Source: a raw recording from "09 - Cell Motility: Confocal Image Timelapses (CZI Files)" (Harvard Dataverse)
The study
Live cells carrying a constitutive red reporter were imaged hourly in hydrogels (3D culture inferred) so that they could be tracked. Species, cell type and gel composition are not stated. There are three conditions, Control, Stiff and CondMed (inferred: untreated, stiffened gel, conditioned medium), each with three gels and three fields per gel, in four sessions.

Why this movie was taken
It is one routine field of that set (Stiff, gel 2, field 3), not chosen for what it shows. Left: red reporter in grey, maximum projection of 27 planes (nominal step 5.67 µm), so depth is lost. Right: the same signal in red over a single middle brightfield plane, which the authors used to track gel drift. 10x/0.30; field 639 µm, 1.07 µm/pixel. 10 frames, 1 h apart, labelled hours 15-24; what hour 0 marks and when stiffening was done are unknown. Drift in xy and focus is uncorrected: motion shared by the whole field is gel or stage drift, and cells may brighten or fade by changing depth. Brightfield also shows objects outside the imaged depth; large round outlines are unidentified. The brightest parts saturate.

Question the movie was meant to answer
Do individual cells change position or shape over these hours, beyond any motion shared by the whole field?

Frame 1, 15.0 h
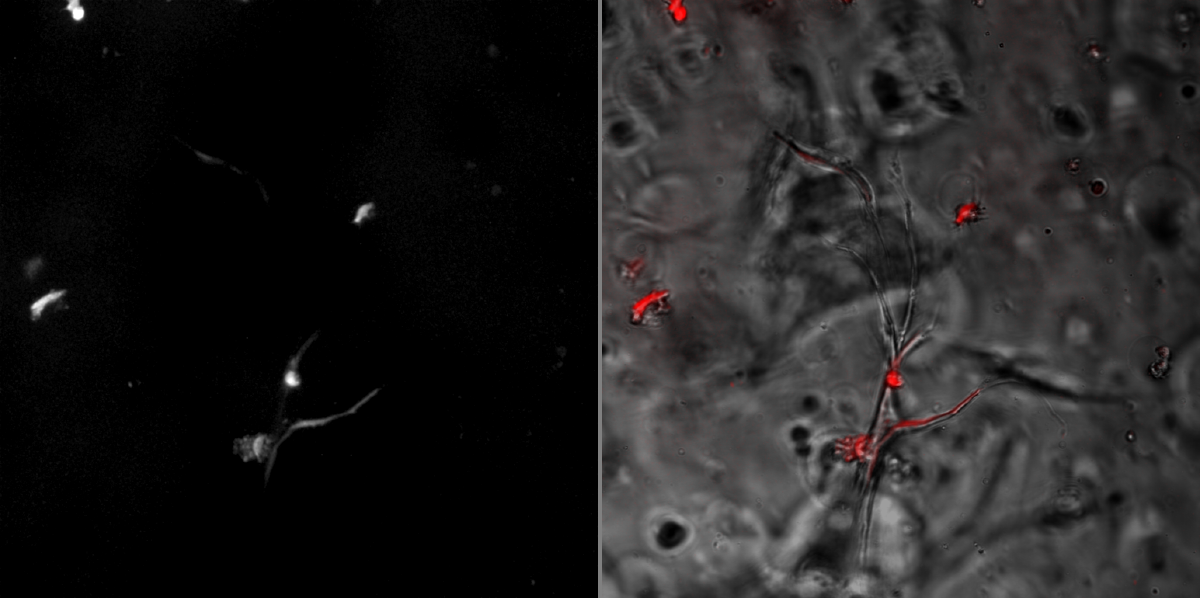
The system is a sparse population of living cells embedded in a hydrogel, each reporting its own volume through a constitutive red protein, so brightness shows where cell body lies rather than any signalling state. To move in such a gel, a cell generally has to push out actin-driven protrusions, grip the matrix, pull its body forward by actomyosin contraction, and either degrade the network or squeeze through gaps. Stiffening can favour adhesion and tension but also confine the cell; this field tests whether cells still move or reshape over nine hours.

At hour 15 the cells are already in contrasting states. Near the centre, several elongated cells or processes converge in a branched bundle: one reporter-positive process runs roughly 100 µm, a compact bright body sits on the strand above it, and a neighbouring blunt-fingered cell carries short projections that end in rounded lobes about 4-5 µm across, possibly blebs, vesicles or fragments, beside a brighter crescent. A faint, slender cell, or pair of cells, shows reporter on two stretches of a strand farther up. Such lengths suggest that these cells had spread before filming began. The isolated cells are short and ragged, perhaps confined, poorly attached or dying.

Many brightfield strands carry little reporter; they may be thin processes, non-expressing cells or tracks left in the gel. A single frame cannot show which cells are motile.

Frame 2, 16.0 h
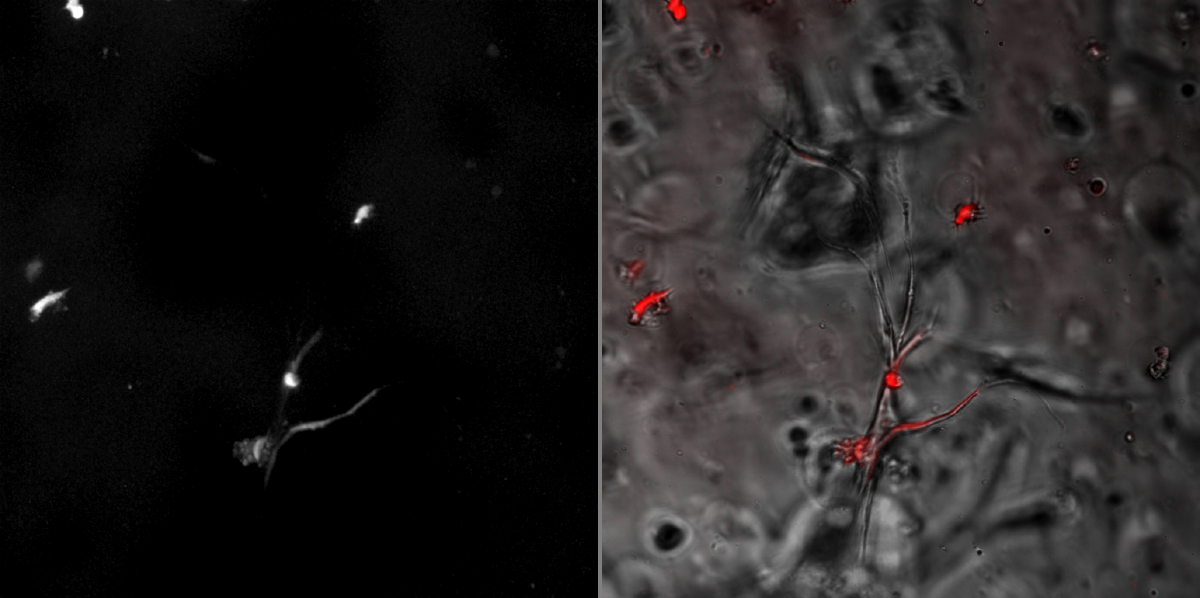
The slender upper cell is the only one whose reporter pattern clearly changes. Its signal ran down the curved strand an hour ago and is now reduced to a short, dim spindle near the strand's outer end, with only a trace on the inner stretch. The cell does not appear to be gathering cytoplasm at that end, because the spindle also dims, by roughly a third, while other cells are as bright or brighter. The strand itself persists in brightfield, so I see no retraction. A large, blurred dark object has become more distinct over the inner part of the strand, and the fluorescence background there is low, so shading or a depth change probably explains much of the loss.

The central bundle holds its branching and position. Its long process reaches perhaps a few micrometres farther, too little to call growth yet. The compact body, the blunt-fingered cell and the isolated cells stay within about 1-4 µm of where they were, so there is no large whole-field drift and no clear cell-body migration this hour. Stable adhesion, confinement or loss of viability could each explain that stillness.

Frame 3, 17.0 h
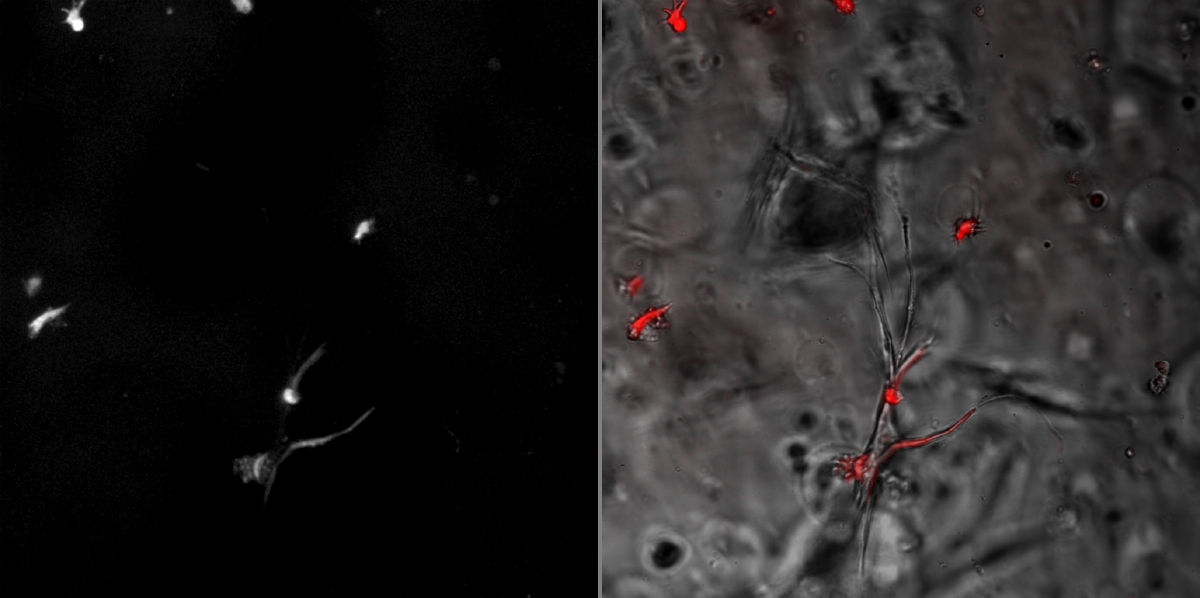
The whole gel, not the cells, moved this hour, and it appears to stretch slightly as it goes: the isolated cells, the compact body and the branched bundle shift together by about 17-18 µm, while brightfield specks near the upper edge move only about 13 µm. Once that shared motion is removed, no cell body has clearly migrated. The blunt-fingered cell keeps its ragged outline and the bundle its branching, so their stillness now looks like real retention in place, though adhesion, confinement and poor viability remain indistinguishable. The cell now showing at the upper edge was probably carried in by the drift.

The long process loses its faint outermost reporter signal, yet its brighter shaft and the thin brightfield strand beyond persist. Cytoplasm may be draining back from the tip, but true retraction is not shown, and the small extension I noted at hour 16 has not been sustained. The slender upper cell fades further as its strand blurs, while a small isolated cell at the left brightens; a change in depth probably contributes to both.

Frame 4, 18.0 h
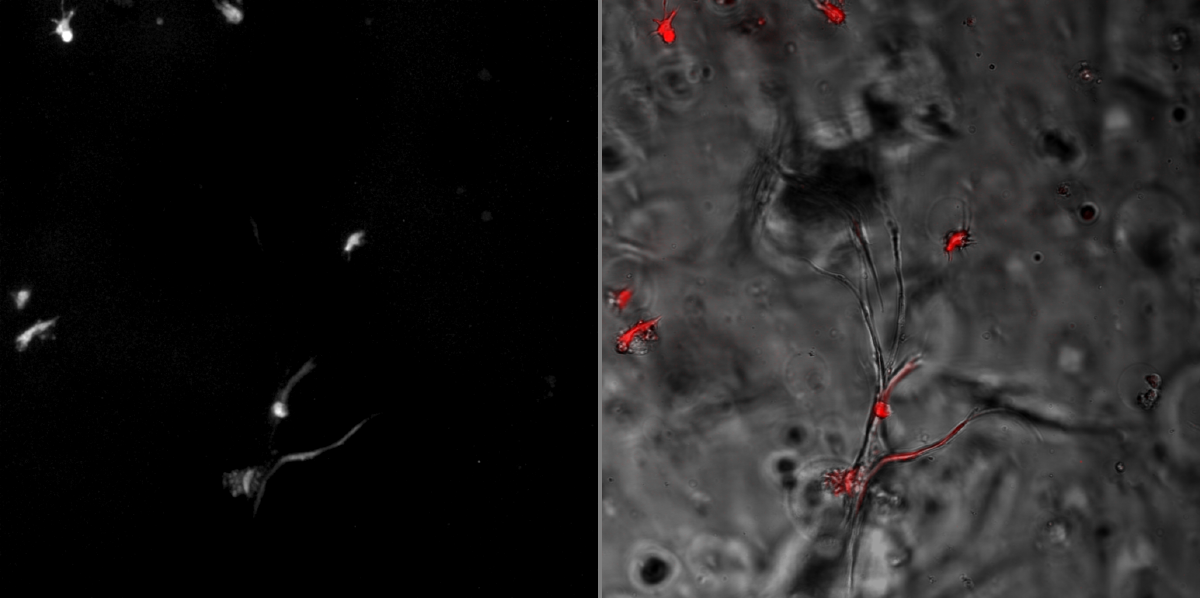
The slender upper cell, or pair of cells, probably stays where it is while the shade over it moves. Its dim reporter has almost vanished from the outer end and strengthens on the inner stretch, roughly 80 µm away after drift is removed, where traces were already present in earlier hours. Meanwhile the large dark blur has shifted relative to the gel, covering the outer end and uncovering the inner stretch. Moving shade explains this more simply than fast migration, though cytoplasmic flow is not excluded.

The gel drifts another 17-18 µm or so, carrying every cell with it. Beyond that, the compact body, the blunt-fingered cell and the isolated cells keep their places and most of their outlines. The spiky isolated cell now shows a thin, faint prong of roughly 10 µm below its body, twice what could be seen an hour ago; it may be extending or filling a spike, or tilting one into view. The long process regains roughly 10-15 µm of faint reporter along a strand already present, so its contents or depth fluctuate, perhaps because the strand is stably anchored.

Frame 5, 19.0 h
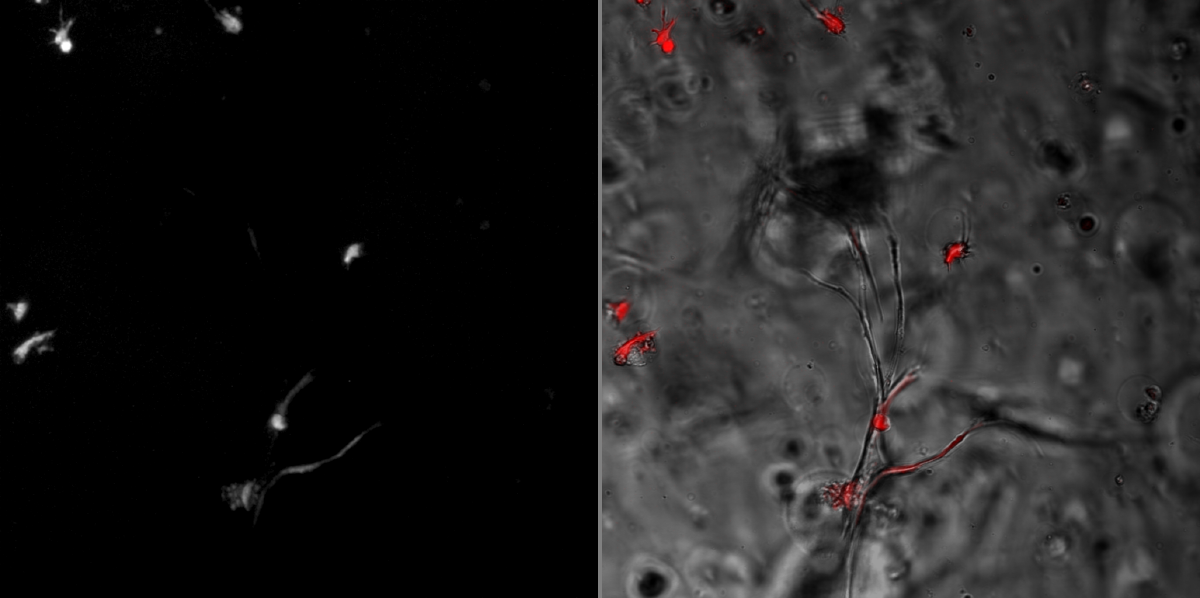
The slender upper cell, or pair of cells, appears to be staying put rather than migrating. After about 13-14 µm of shared gel drift is removed, its inner reporter stretch lies where it was an hour ago and is slightly clearer. A very faint trace also returns near the strand's outer end. Signal at both places together argues against one cell body shuttling between them. The large dark blur hardly followed the gel, which supports moving shade.

The long process carries faint reporter some 10-15 µm farther along its existing strand, while its bright end barely moves. Its outer part has also gained on its inner shaft. Cytoplasm may be flowing toward the tip, but tilt or depth could shift the balance too, and similar reach has come and gone before.

The compact body and the isolated cells keep their places. The spiky cell still shows its thin lower prong, and the left-hand cell's second, shorter arm stands out more from its body. Several cells look dimmer together, and cells in unrelated control gels dim at the same hour, so this is a shared imaging change rather than bleaching or loss of reporter here.

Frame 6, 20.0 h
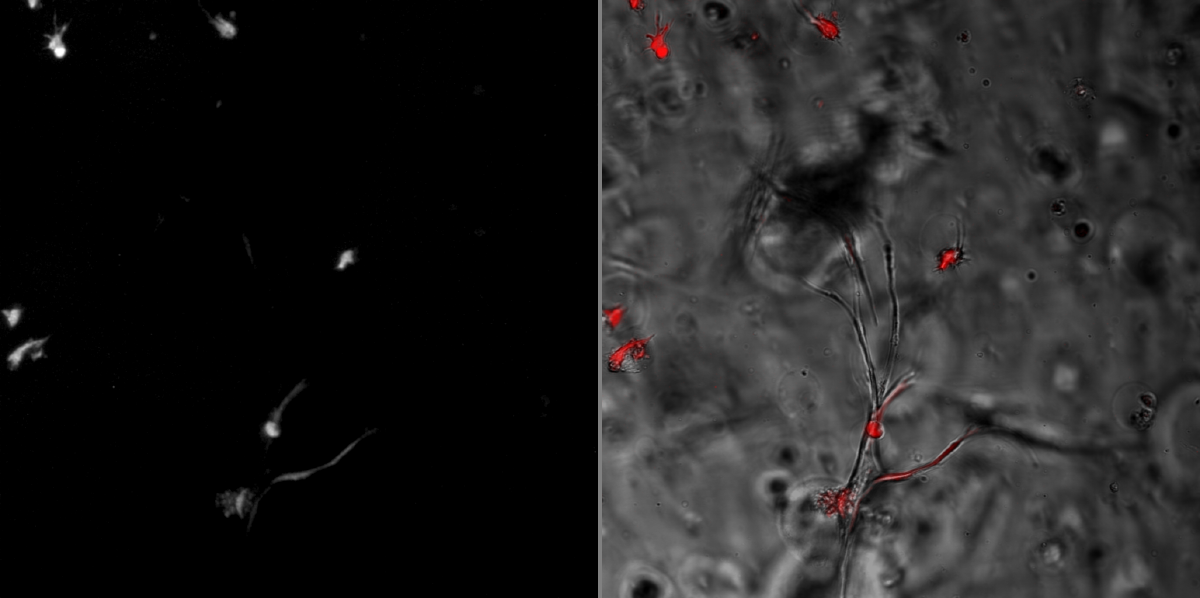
The cells are holding their places: about 9-10 µm of shared gel drift accounts for nearly all the displacement of the compact body, the isolated cells and the branched bundle. The long process keeps its reach along the existing strand, so the outward spread at hour 19 has not continued. That fits stable anchorage or confinement, but does not distinguish them.

Overall brightness is no higher than an hour ago, yet two local differences stand out. The spiky isolated cell's thin lower prong no longer carries visible reporter, while its body and other spikes persist; it may have withdrawn cytoplasm from the prong, or tilted it out of view. In the left-hand isolated cell, the second arm is now more than half as bright as the body, so the cell looks forked. It could be filling a side branch, but a smaller neighbour has been brightening since hour 15 with changing brightfield focus, so a shared depth change is at least as likely.

The slender upper cell, or pair, still has faint signal on both the inner and outer stretches, supporting the stay-put reading. A separate, fainter trace lies on a neighbouring strand beyond the outer stretch. I see no clear migration.

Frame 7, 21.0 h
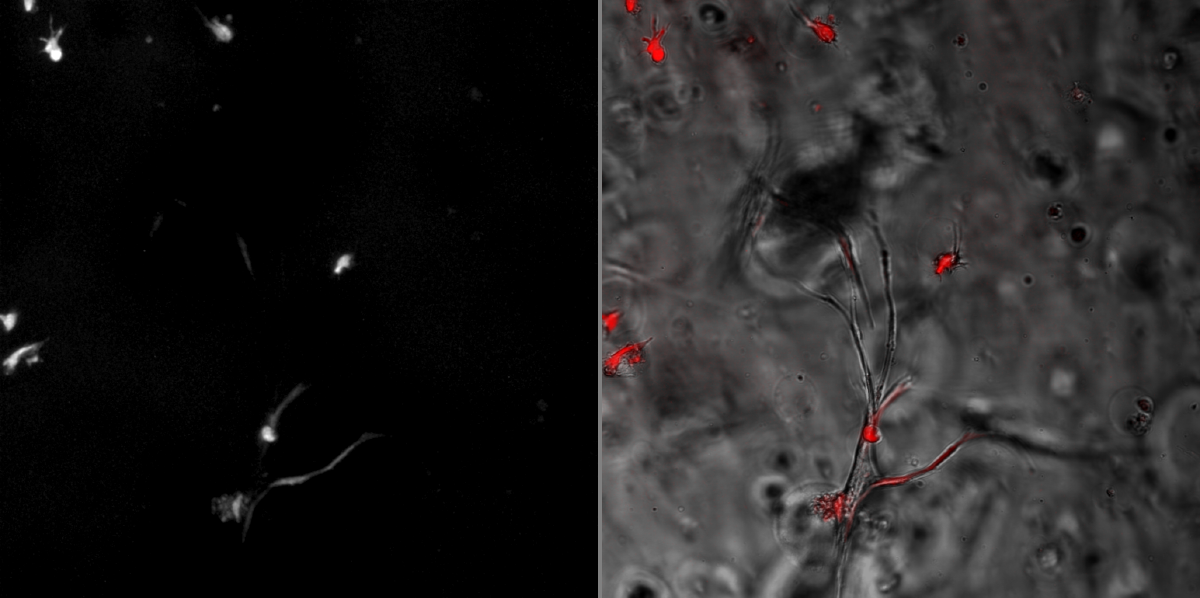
The cells still hold their places: about 6 µm of shared gel drift accounts for the movement of the compact body, the isolated cells and the branch points of the bundle. Reporter now appears 10 µm or more farther along the long process, ending in a small flare, and its opposite end is easier to follow as it bends down the lower strand. This may therefore be one elongated cell stretched both ways from the junction, rather than a process belonging to the blunt-fingered cell. The whole session brightens this hour, but the background is now only about as bright as at hour 15, when the same strand carried clear reporter some 25 µm less far. Cytoplasm may have moved outward along a strand already present; a change of tilt, depth or shade there could give the same picture.

The slender upper cell or cells show the inner stretch more clearly, in the same place, while the outer stretch stays faint. A third signal strengthens on a neighbouring, steeper strand about 30 µm from the outer stretch, so it is probably another thin process coming into view. The isolated cell beside those strands keeps its outline, without the lower prong. Anchorage, confinement and low viability remain unresolved.

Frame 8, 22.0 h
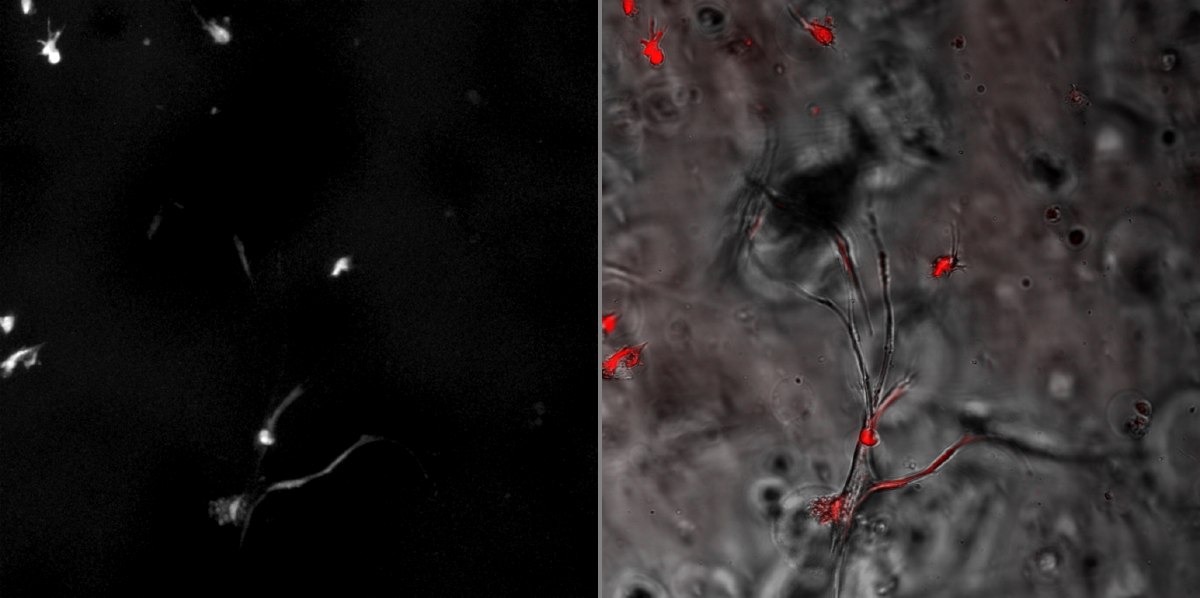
The cells remain in place: about 4 µm of shared gel drift accounts for the displacement of the compact body, the isolated cells and the branched bundle. Drift has slowed over recent hours, yet no independent migration has emerged. The blunt-fingered and spiky isolated cells keep their outlines.

The long process keeps its extended reach, and its outer half brightens more than its inner shaft. Cytoplasm may be shifting outward, although depth, tilt or shade could do the same. A barely visible trace also curves beyond the bright tip along a strand already present in brightfield. Faint reporter is slightly easier to follow on several upper strands, including a trace on the right-hand one, so some strands may hold thin or weakly expressing cytoplasm rather than being empty tracks. Fluorescence background rises this hour, as it does in control gels, and helps reveal these traces.

That haze is missing around the large dark object, and the haze-free patch has barely moved while the gel has travelled more than 50 µm. This supports my shading explanation for the slender upper cell's earlier losses. Its inner stretch brightens, its outer stretch stays faint, and the separate signal on the steeper neighbouring strand strengthens. Stable anchorage or confinement remains plausible, and viability is untested.

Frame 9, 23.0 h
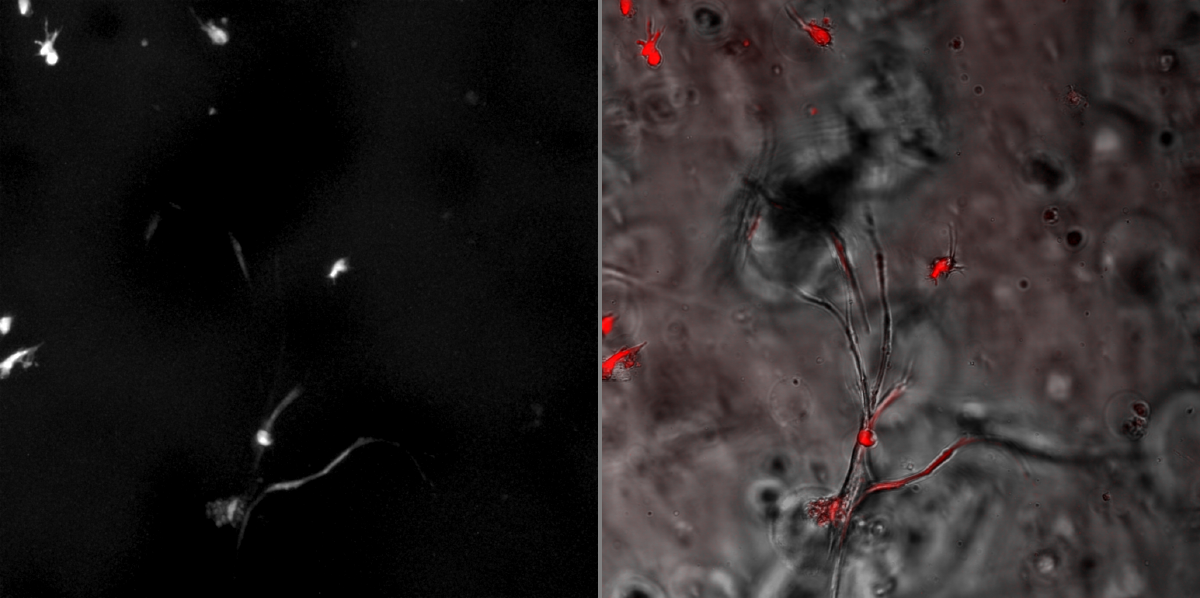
The cells remain in place while the gel settles further: only about 2-3 µm of shared drift carries the compact body, bundle and isolated cells, and no cell body clearly migrates beyond it.

The spiky isolated cell again shows a narrow prong of about 5 µm below its lower end, where a similar prong was visible at hours 18-19 and lost at hour 20. The cell may be repeatedly filling the same spike with cytoplasm, or a slight tilt or depth change may bring a persistent spike in and out of view; its other spikes persist. This return at one site does not amount to an advancing protrusion.

The faint reporter beyond the long process's bright tip can be followed farther along its curve. A thin strand was already visible there in brightfield, so this is probably a fine, pre-existing extension of the cell rather than new outgrowth. The outer half of the process also continues to gain on the inner shaft, which a general rise in detection would not produce; outward flow, tilt or lifting shade could. The right-hand upper strand shows its trace more clearly, strengthening the idea that it contains some reporter-positive cytoplasm.

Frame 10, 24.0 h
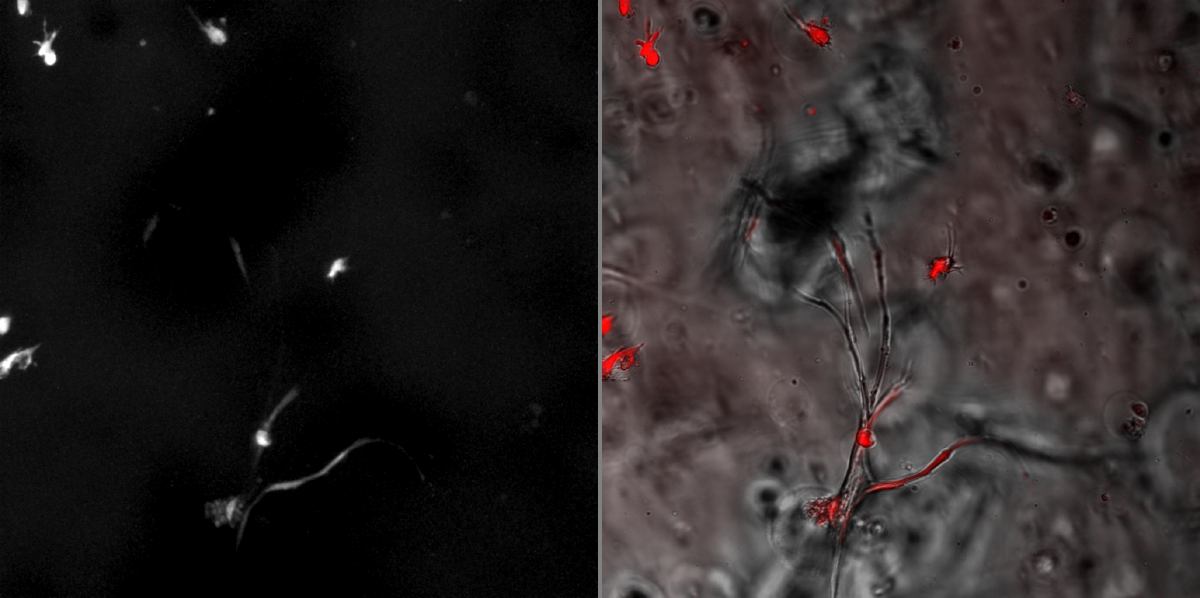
The cells end the movie in place: only about 1-2 µm of shared drift remains, and the compact body, blunt-fingered cell and spiky isolated cell keep their positions relative to the gel. The spiky cell still ends in its narrow prong, which has not lengthened, so it is probably a persistent spike rather than an advancing protrusion. The left-hand cell keeps its second arm but is partly cut off by the field edge.

The long process keeps the faint curved extension beyond its shaft. Its outer half is now about as bright as its inner shaft, against roughly half as bright at hour 15, so reporter has either shifted outward or come better into view there. Both stretches of the slender upper cell, or cells, persist, with the outer one very faint and a separate signal on the steeper strand beside it.

Across the nine hours, roughly 70 µm of decelerating shared drift near the bundle accounts for nearly all displacement. I see no clear independent migration, and only small, ambiguous shape changes. Anchorage to the matrix, confinement or low viability could each produce this stillness; retained reporter alone does not prove the cells are alive. Cells in two control fields from the same hours are just as static, so nothing here ties the stillness to stiffening.

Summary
These cells move, if at all, by extending actin-driven protrusions, gripping the gel and contracting, while the surrounding network must yield. The constitutive reporter marks where cytoplasm lies, not signalling. At hour 15 the population already held two forms: long cells or processes joined in a branched bundle, and short, spiky isolated cells.

Over nine hours the gel carried everything about 70 µm near the bundle, fastest at hours 17-18 and slowing to 1-2 µm by hour 24. Within that moving frame, the compact body, the blunt-fingered cell and the isolated cells stayed put. The long process fluctuated until hour 18, then carried reporter farther along an existing strand, and its outer half rose from about half to nearly the full brightness of its inner shaft. The slender upper cell, or pair, dimmed at hours 16-17 and then showed its inner stretch, best explained by shade that did not follow the gel; a third signal, on a separate strand, strengthened from about hour 20. Overall brightness fell to hours 19-20 and background rose late in other gels too, so those are imaging changes. Adhesion, confinement or poor viability could each explain the stillness.

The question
The movie answers this partly. For position, the answer is fairly clear: no cell body migrated independently between hours 15 and 24. The cells that could be followed throughout stayed within about 5 µm of the gel, and within 1-2 µm after hour 17. Slow movement in depth would be missed.

For shape, the answer is uncertain. The spiky cell's thin lower prong was clearest at hours 18-19, lost at hours 20-22 and back at hour 23. The left-hand isolated cell's second arm brightened relative to its body until about hour 21, but a neighbour brightened alongside it with changing focus. The long process shifted its reporter outward from hour 19. Cytoplasmic flow, tilt, depth or shade could produce these. Cells in two control fields over the same hours also stayed in place, so this field gives no reason to blame stiffening. In other work, fibroblasts invaded softer fibrin-based gels faster (PMC6481723), but matrix stiffness is only one possible brake: tumour cells in a synthetic gel stopped moving when its adhesive peptide was scrambled (PMC3857815).

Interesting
First, the gel appears to deform. Objects near the bundle move about 15-20 µm farther than those near the upper edge, an apparent stretch of about 4% along the main drift and 1.5% across it, shared by non-cellular objects. A field in another stiff gel stretches similarly; two control fields and a conditioned-medium field change by less than 1%. All three stiff fields I compared drift farther than those other three. Continued swelling or relaxation after stiffening is one guess; mounting, tilt or cell traction are others. I am confident of the gradient, not its cause. Embedded beads in cell-free stiff and control gels would test it.

Second, the long process may belong to one bipolar cell spanning 200 µm or more, and may be moving cytoplasm outward within a strand that already exists. At matched background brightness, reporter reached some 25 µm farther at hour 21 than at hour 15. Confidence is moderate for the redistribution in the image, low for flow and for a single cell. Membrane and nuclear labels with finer z-sections could settle it.

Third, the blunt-fingered cell's rounded lobes are present from hour 15 and remain recognisable at hour 24, with only slightly sharper contrast. They could be blebs, vesicles or fragments of a dying cell, but a lasting pattern does not suggest active blebbing or progressive break-up. Similar lobed clumps occur in control gels, so they need not reflect stiffening. Membrane imaging every few minutes with viability and caspase dyes would distinguish these.

